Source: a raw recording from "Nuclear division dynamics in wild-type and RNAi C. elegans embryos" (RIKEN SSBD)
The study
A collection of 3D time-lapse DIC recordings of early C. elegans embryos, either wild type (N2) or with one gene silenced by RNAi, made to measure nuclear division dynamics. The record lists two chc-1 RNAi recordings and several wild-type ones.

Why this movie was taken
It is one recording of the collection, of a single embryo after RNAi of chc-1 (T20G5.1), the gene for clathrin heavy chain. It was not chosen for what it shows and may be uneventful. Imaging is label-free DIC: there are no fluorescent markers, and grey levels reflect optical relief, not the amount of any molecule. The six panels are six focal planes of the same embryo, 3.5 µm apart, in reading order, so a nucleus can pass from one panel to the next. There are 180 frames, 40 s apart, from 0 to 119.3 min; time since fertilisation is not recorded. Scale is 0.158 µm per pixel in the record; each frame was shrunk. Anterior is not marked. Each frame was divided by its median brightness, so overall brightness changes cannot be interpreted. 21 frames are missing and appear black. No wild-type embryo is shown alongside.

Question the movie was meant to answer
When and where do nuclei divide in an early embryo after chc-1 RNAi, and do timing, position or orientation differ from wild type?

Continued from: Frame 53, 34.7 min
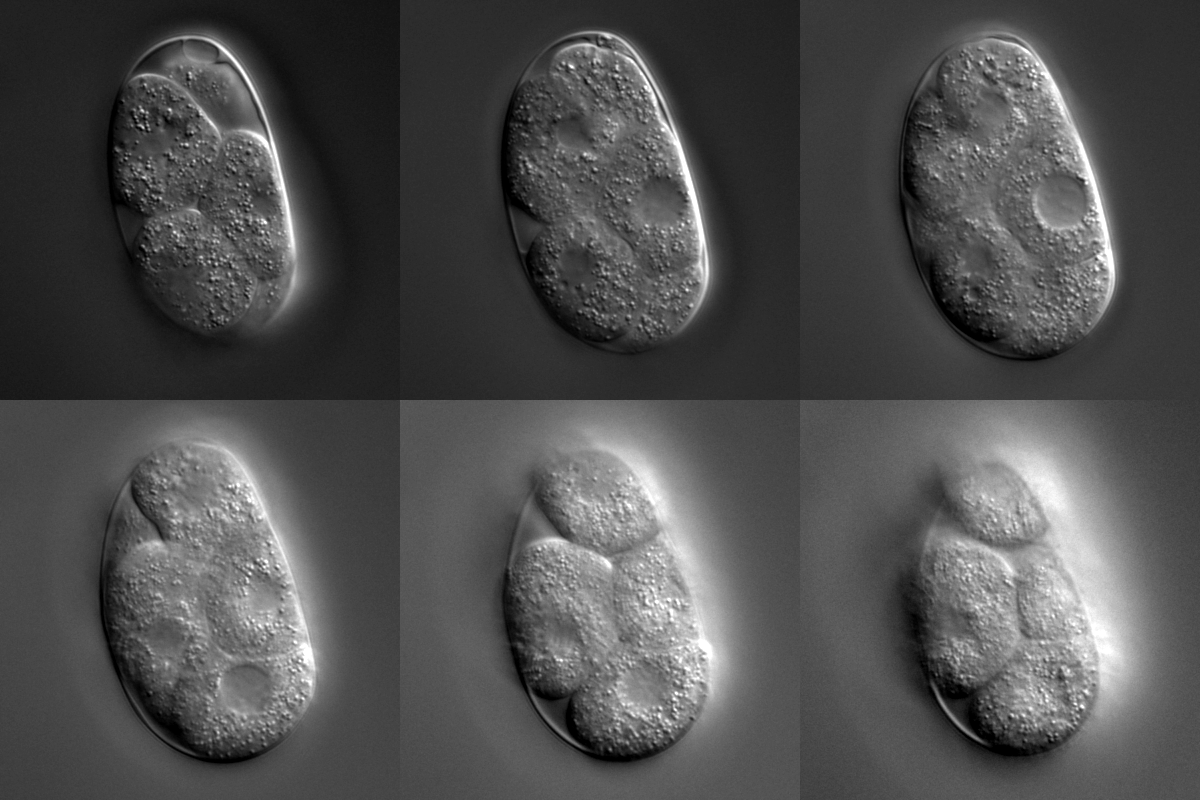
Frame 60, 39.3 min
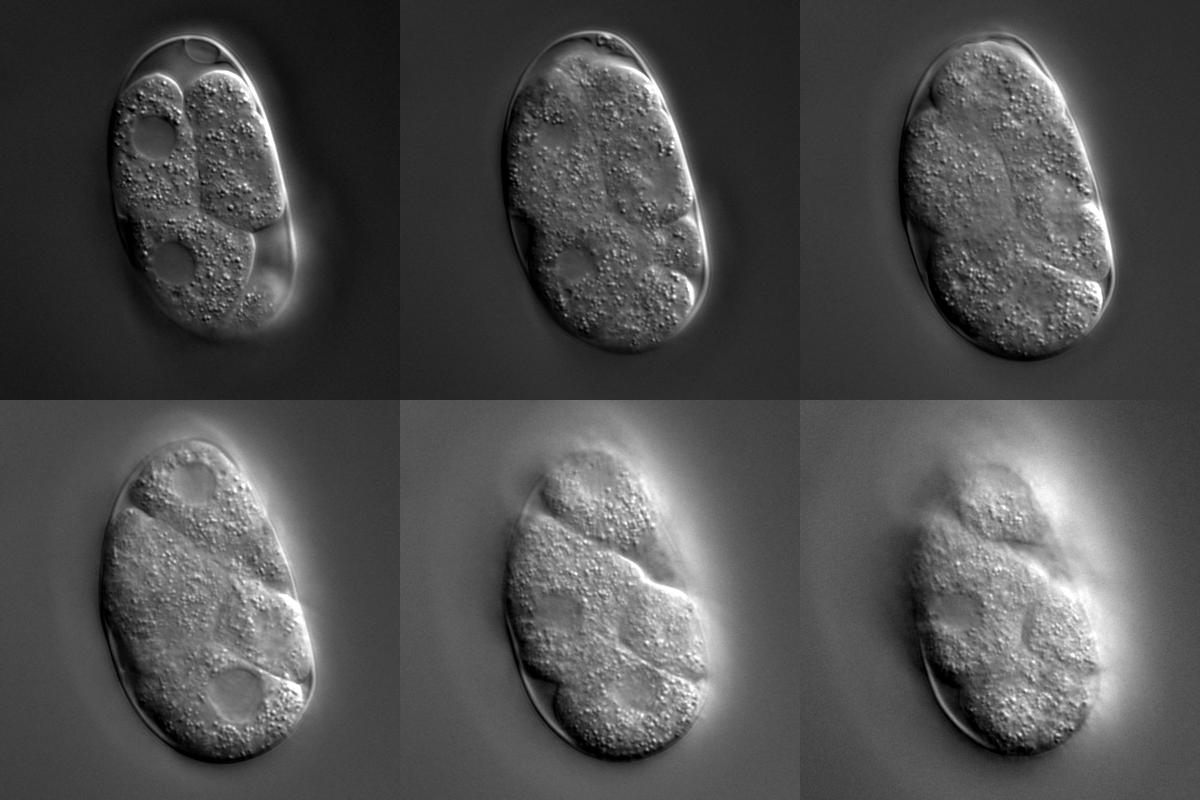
EMS is now cleaving into MS and E, while the four AB daughters have returned to interphase. EMS's nucleus is still bounded at 35.3 min but gone by 38.0 min, when the cell has elongated; by 39.3 min a cleft indents its free ventral side. The anterior lobe, presumptive MS, lies in the first planes and pushes forward beside ABar, while presumptive E lies deeper, against P2. The axis is thus anterior-posterior with a tilt through the thickness. In wild type, Wnt and Src signalling from P2 orients this spindle and specifies E, so orientation seems to succeed despite the RNAi, though fate is not visible. Complete closure cannot be confirmed.

Clear nuclei now mark ABar and ABpr in the first plane, ABal in the fourth and ABpl in the deepest two. They have moved apart through the depth and enlarged, confirming the tilted left-right divisions. P2's nucleus remains sharply bounded, so it lags EMS, as in wild type.

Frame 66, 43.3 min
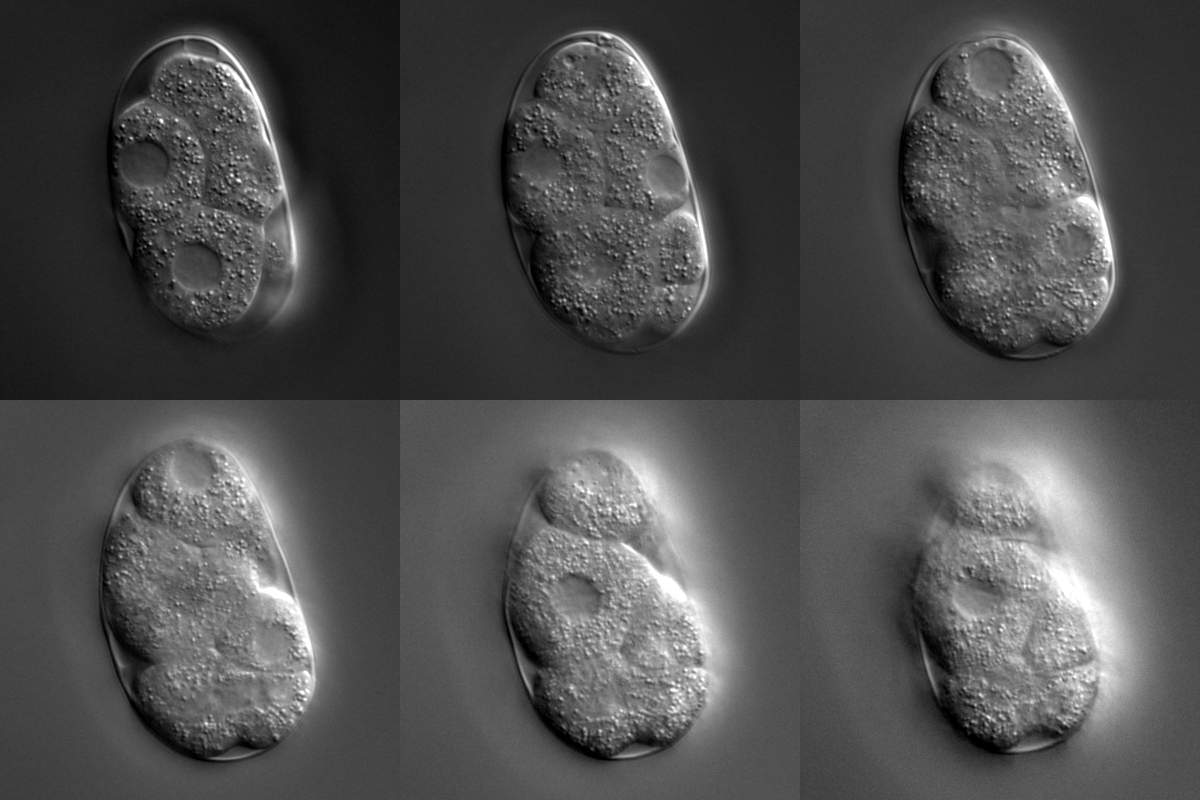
P2 is now cleaving into presumptive C and P3, the last division needed to reach eight cells. Its nucleus is still bounded at 40.0 min, loses definition at 40.7 and is gone by 42.0; by 43.3 min a notch indents the posterior surface in several planes. The furrow parts a larger dorsal lobe, presumably C, from a smaller ventral one beside E, presumably P3. In wild type, MES-1/SRC-1 signalling at the E contact helps place P3 here, so axis and asymmetry look normal despite the RNAi. Inner cytoplasm still looks continuous, so cytokinesis is unfinished.

MS and E have rebuilt nuclei, clear by 43.3 min in the second and third planes, showing that EMS completed nuclear division.

Meanwhile, ABal moves into the anterior pole and toward the first planes as ABar slips posteriorly, while ABpl's nucleus shifts slightly anteriorly. Changing contacts and tension inside the tight shell probably drive this repacking. All four AB nuclei remain bounded, in interphase.

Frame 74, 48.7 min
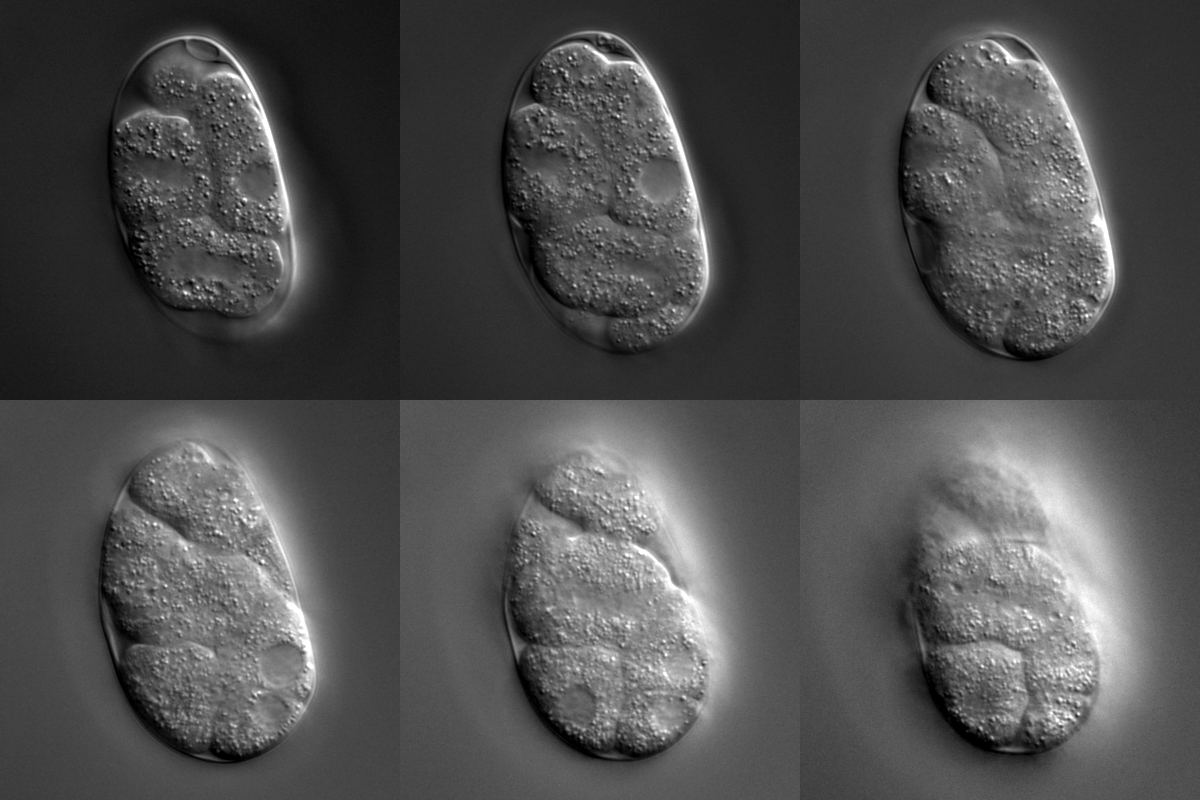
All four AB granddaughters have entered mitosis almost together, while the P1-derived cells stay in interphase. ABar, ABpr, ABal and ABpl still have bounded nuclei at 46.0 min and have lost them by 48.0. This comes roughly 14 to 16 minutes after their mothers' envelope breakdown, so AB synchrony persists despite the RNAi.

ABpr and ABpl then widen dorsoventrally between 48.0 and 48.7 min, with granule-poor zones stretched the same way, probably spindles approaching or entering anaphase. ABal elongates obliquely along the ventral side, tilting its rear boundary and withdrawing from the deepest plane. ABar's clear zone also looks transverse; in wild type, Wnt from C turns its spindle away from its sisters' direction, but that cannot be judged yet. No completed furrow is visible in these cells.

P2 has finished nuclear division: a straight boundary separates C and P3, each with a small re-formed nucleus, P3's close to E's. MS and E keep intact nuclei, so they lag AB, as in wild type.

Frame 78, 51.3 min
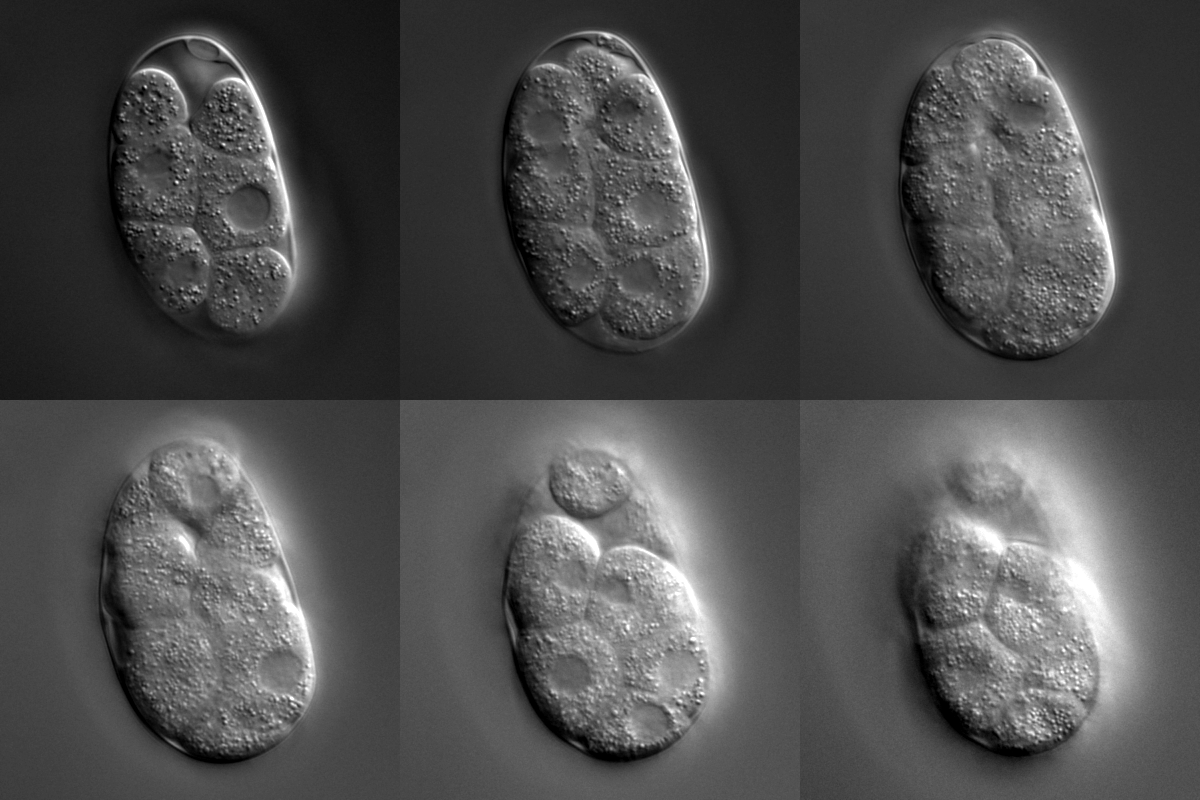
All four AB granddaughters complete nuclear division, so the embryo is passing from eight to twelve cells. ABpr has a posterior notch by 49.3 min and a dorsoventral boundary by 50.0; ABpl likewise splits in the deepest planes between 49.3 and 50.0. ABal cleaves obliquely through the thickness, leaving one rounded daughter deep at the anterior tip and the other shallow and ventral.

ABar instead extends anteriorly into space ABal vacates, and by 51.3 min has two close nuclei aligned anterior-posteriorly in the second plane; a complete boundary between them is unclear. Its earlier transverse clear zone therefore did not predict the division axis. This turn away from its sisters matches wild type, where Wnt from C orients ABar. Clathrin adaptors support Wnt secretion in other *C. elegans* tissues, so enough signalling probably survives the RNAi.

MS and E remain in interphase, while C's and P3's nuclei enlarge, probably through import and decondensation.

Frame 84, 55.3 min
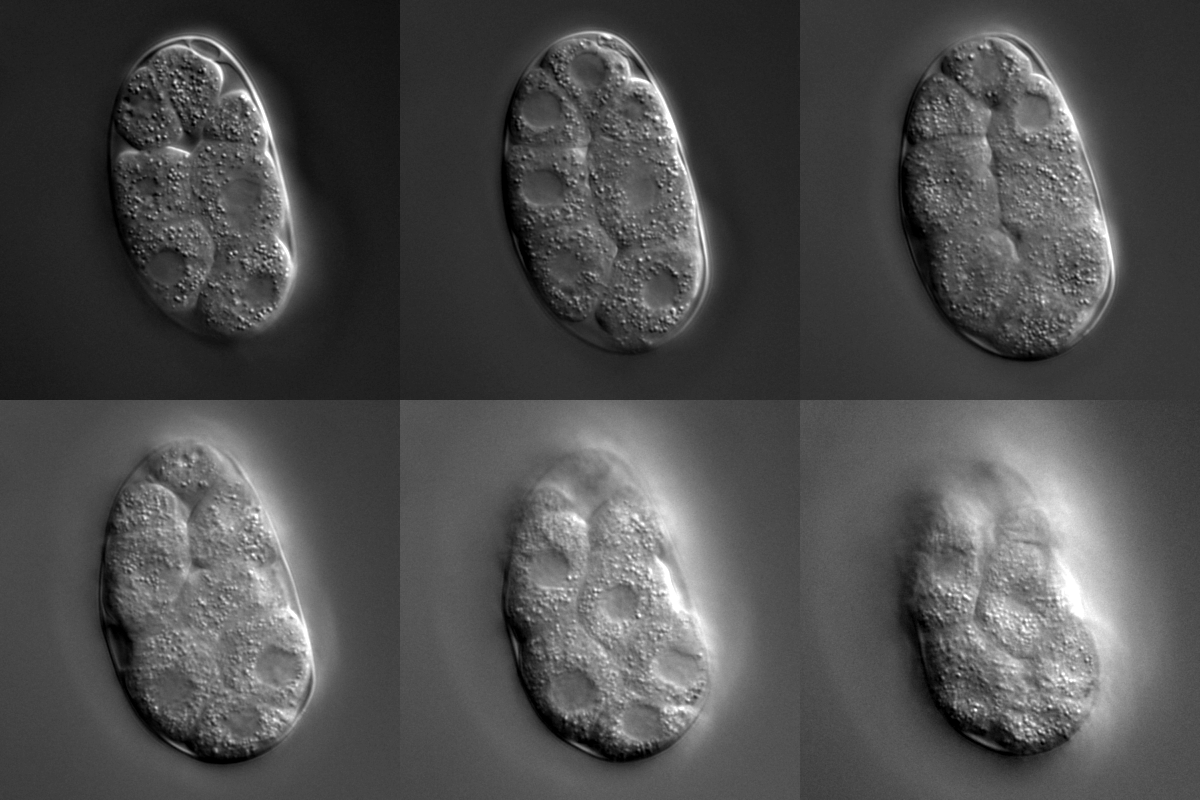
The embryo is repacking its twelve cells while MS enters mitosis. MS's nucleus is still bounded at 54.0 min, blurs by 54.7 and is an ill-defined granule-poor patch by 55.3, so its envelope has probably broken down, several minutes after the AB cells'. E's nucleus is still outlined, perhaps less crisply, while C and P3 remain in interphase. MS thus leads E, as in wild type.

ABal's daughters trade depths: the anterior one rises from the deep planes, its nucleus reaching the second plane by 55.3, and fills the anterior gap, while the ventral one sinks toward the third plane beside MS. ABpl's daughters spread anteriorly into the vacated deep space, probably through adhesion and cortical tension within the shell.

A clear boundary now separates ABar's daughters, confirming their anterior-posterior division. All eight AB nuclei appear to be in interphase. MS's contact with the ventral ABal daughter could support wild-type-like GLP-1/Notch signalling, though none is visible.

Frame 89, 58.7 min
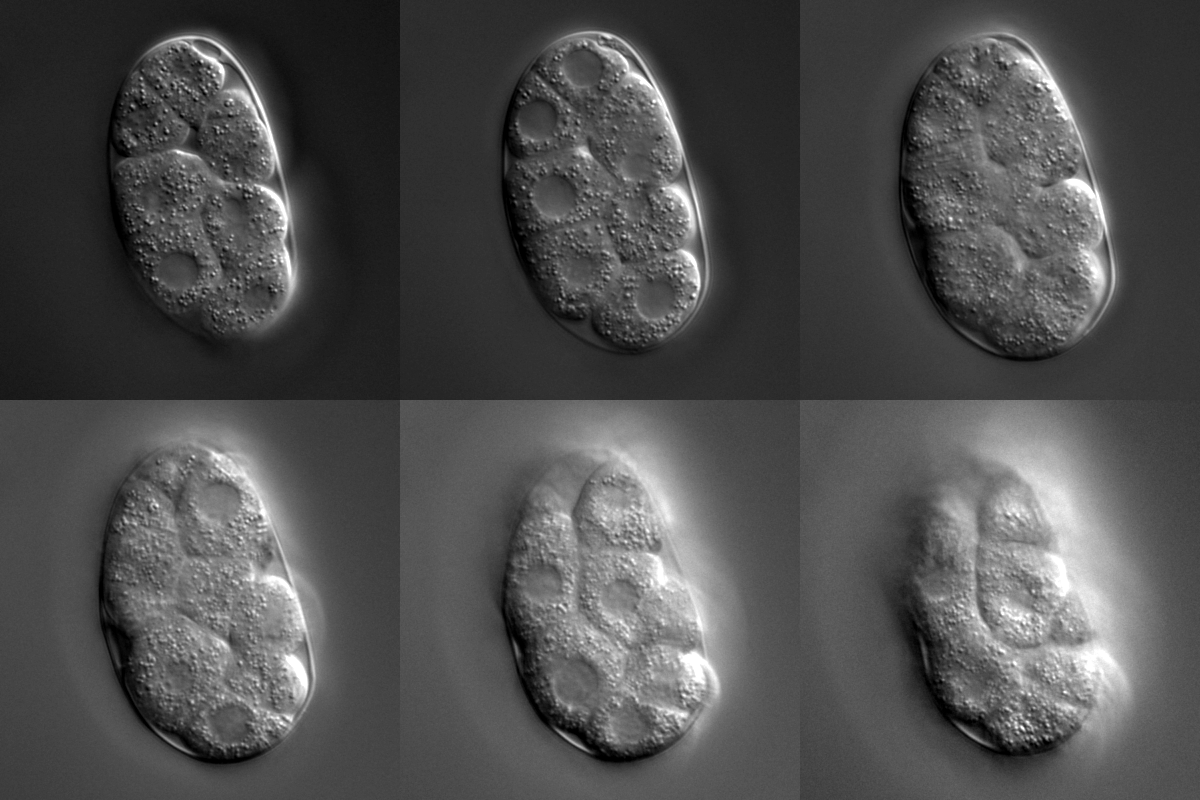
MS has cleaved into an anterior daughter (MSa) and a posterior one (MSp), and E is following, taking the embryo from twelve cells toward fourteen. MS lengthens anterior-posteriorly at 56.7 min, with a shallow ventral indentation that becomes a deep cleft by 57.3. E's nucleus fades into a broad granule-poor zone between 56.0 and 56.7 min, probably envelope breakdown. A notch then appears on E's ventral side at 58.0–58.7 min, while a new anterior wedge emerges in the deepest plane. Both stages trail MS by roughly 1.5 min, preserving the wild-type order. E's axis is roughly anterior-posterior, but its cytokinesis cannot be called complete.

As MSa pushes forward, ABal's ventral daughter sinks: its nucleus moves from the third plane to the fourth by 56.7 min, and the cell occupies the deep anterior space. Anaphase elongation inside the tight shell probably helps displace it.

C, P3 and the visible AB nuclei remain bounded. Furrowing therefore still proceeds despite the RNAi, although residual clathrin cannot be excluded.

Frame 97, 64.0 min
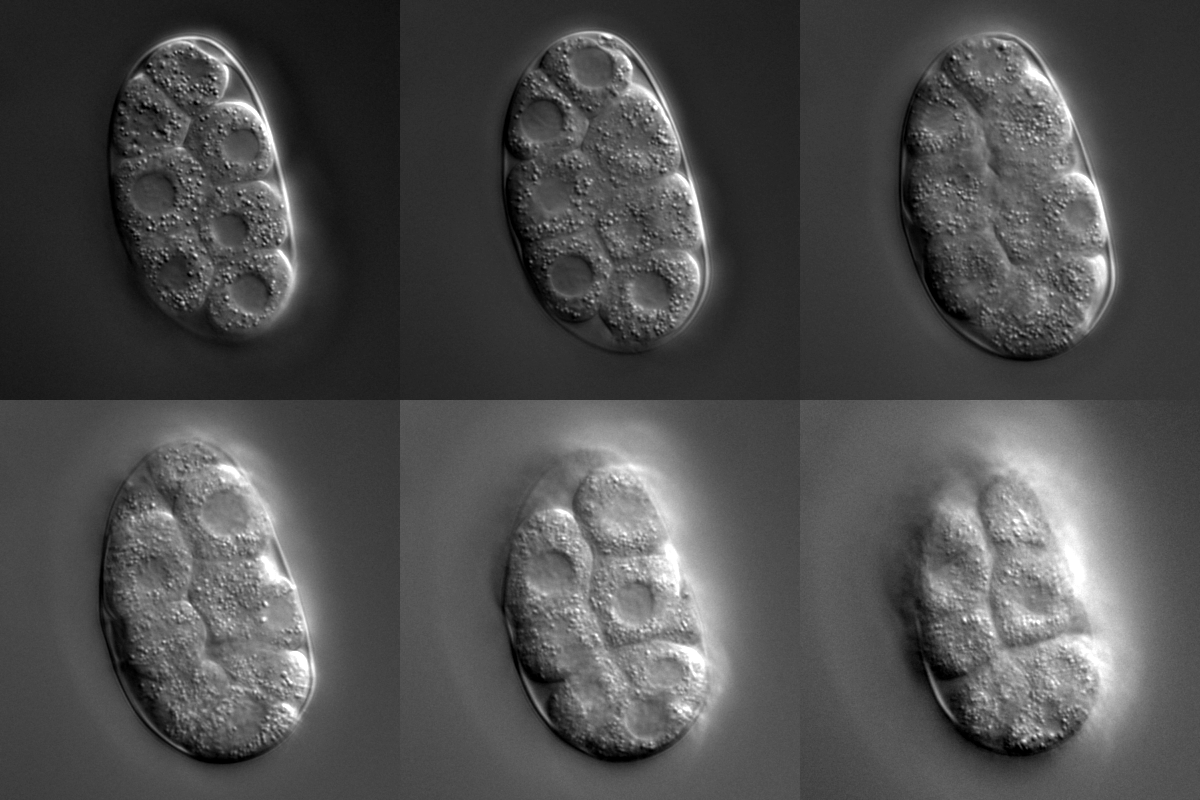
C is now cleaving into presumptive Ca, anterior, and Cp, posterior, taking the embryo from fourteen toward fifteen cells. C's nucleus loses its sharp outline by about 61 min, and an elongated granule-poor zone, probably the spindle region, occupies the cell by 62.0. A dorsal notch at 63.3 min becomes a deep cleft in the deepest plane by 64.0, but full closure is not visible. C trails E by about five minutes, while P3's nucleus, clear until 62.0, still seems present, so the wild-type order MS, E, C holds despite the RNAi.

MSa and MSp rebuild nuclei along the ventral side of the first plane, distinct by 61.3 min and larger by 64.0. A round nucleus in presumptive Ea, in the third plane, and a fainter clear zone in presumptive Ep, deeper, indicate that E completed nuclear division. E's deep wedge retreats as ABpl's daughters broaden beside it, probably by repacking rather than gastrulation.

All eight AB nuclei appear bounded, so their next synchronous mitosis has not visibly begun.

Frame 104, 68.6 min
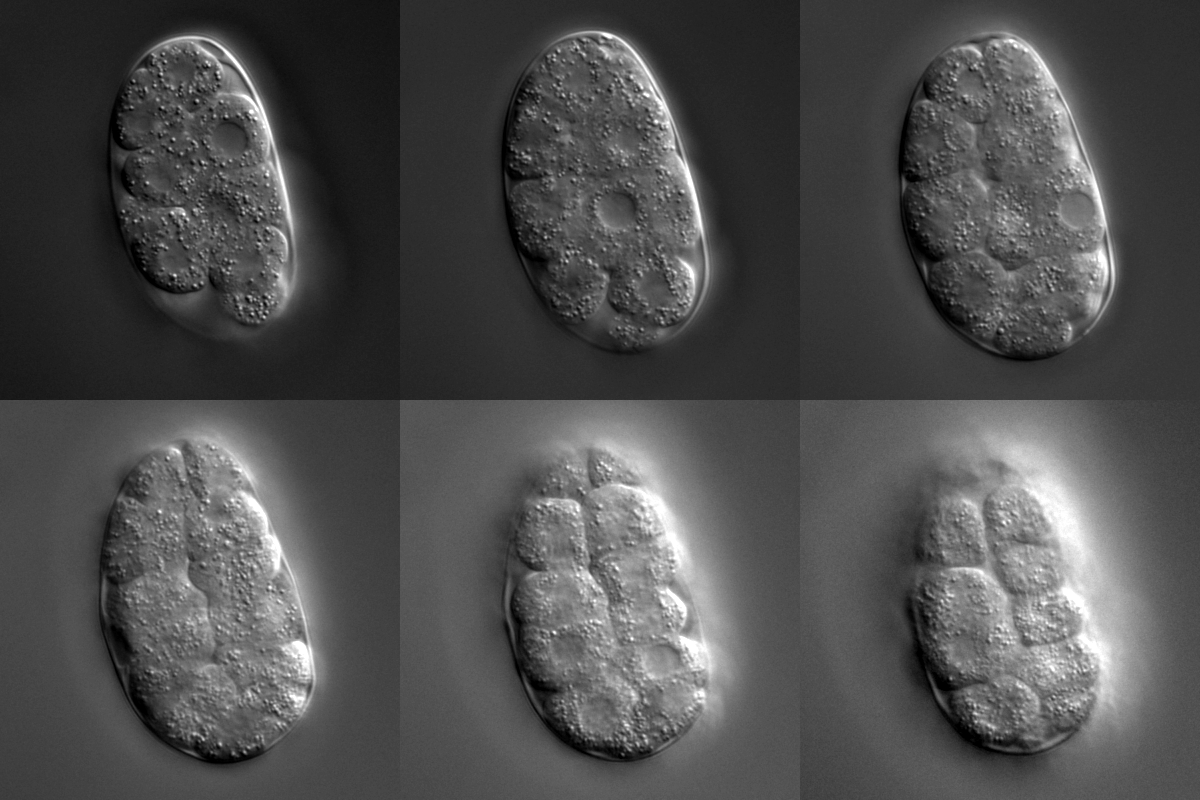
The eight AB descendants have gone through their next mitosis in near synchrony, taking AB toward sixteen cells and the embryo past its fifteen-cell stage. Most AB nuclei are bounded at 65.3 min and have lost their outlines by 66.6, roughly 18 to 19 minutes after the previous AB breakdown, against 14 to 16 before, so the cycle is probably lengthening, as in wild type.

Anaphase and cleavage follow quickly. The deep dorsal ABpl daughter stretches anterior-posteriorly by 68.0 min and has a transverse boundary at 68.6, while its ventral neighbour also splits. Not every AB furrow can be confirmed closed.

MSa, MSp and Ea keep sharp nuclei, preserving the AB-first order. MSp's nucleus shifts from the first to the second plane between 68.0 and 68.6 min, probably pushed inward by elongating AB cells rather than gastrulating; Ea stays at the surface. A boundary now separates C's daughters, with faint re-formed nuclei. P3's division is not evident.

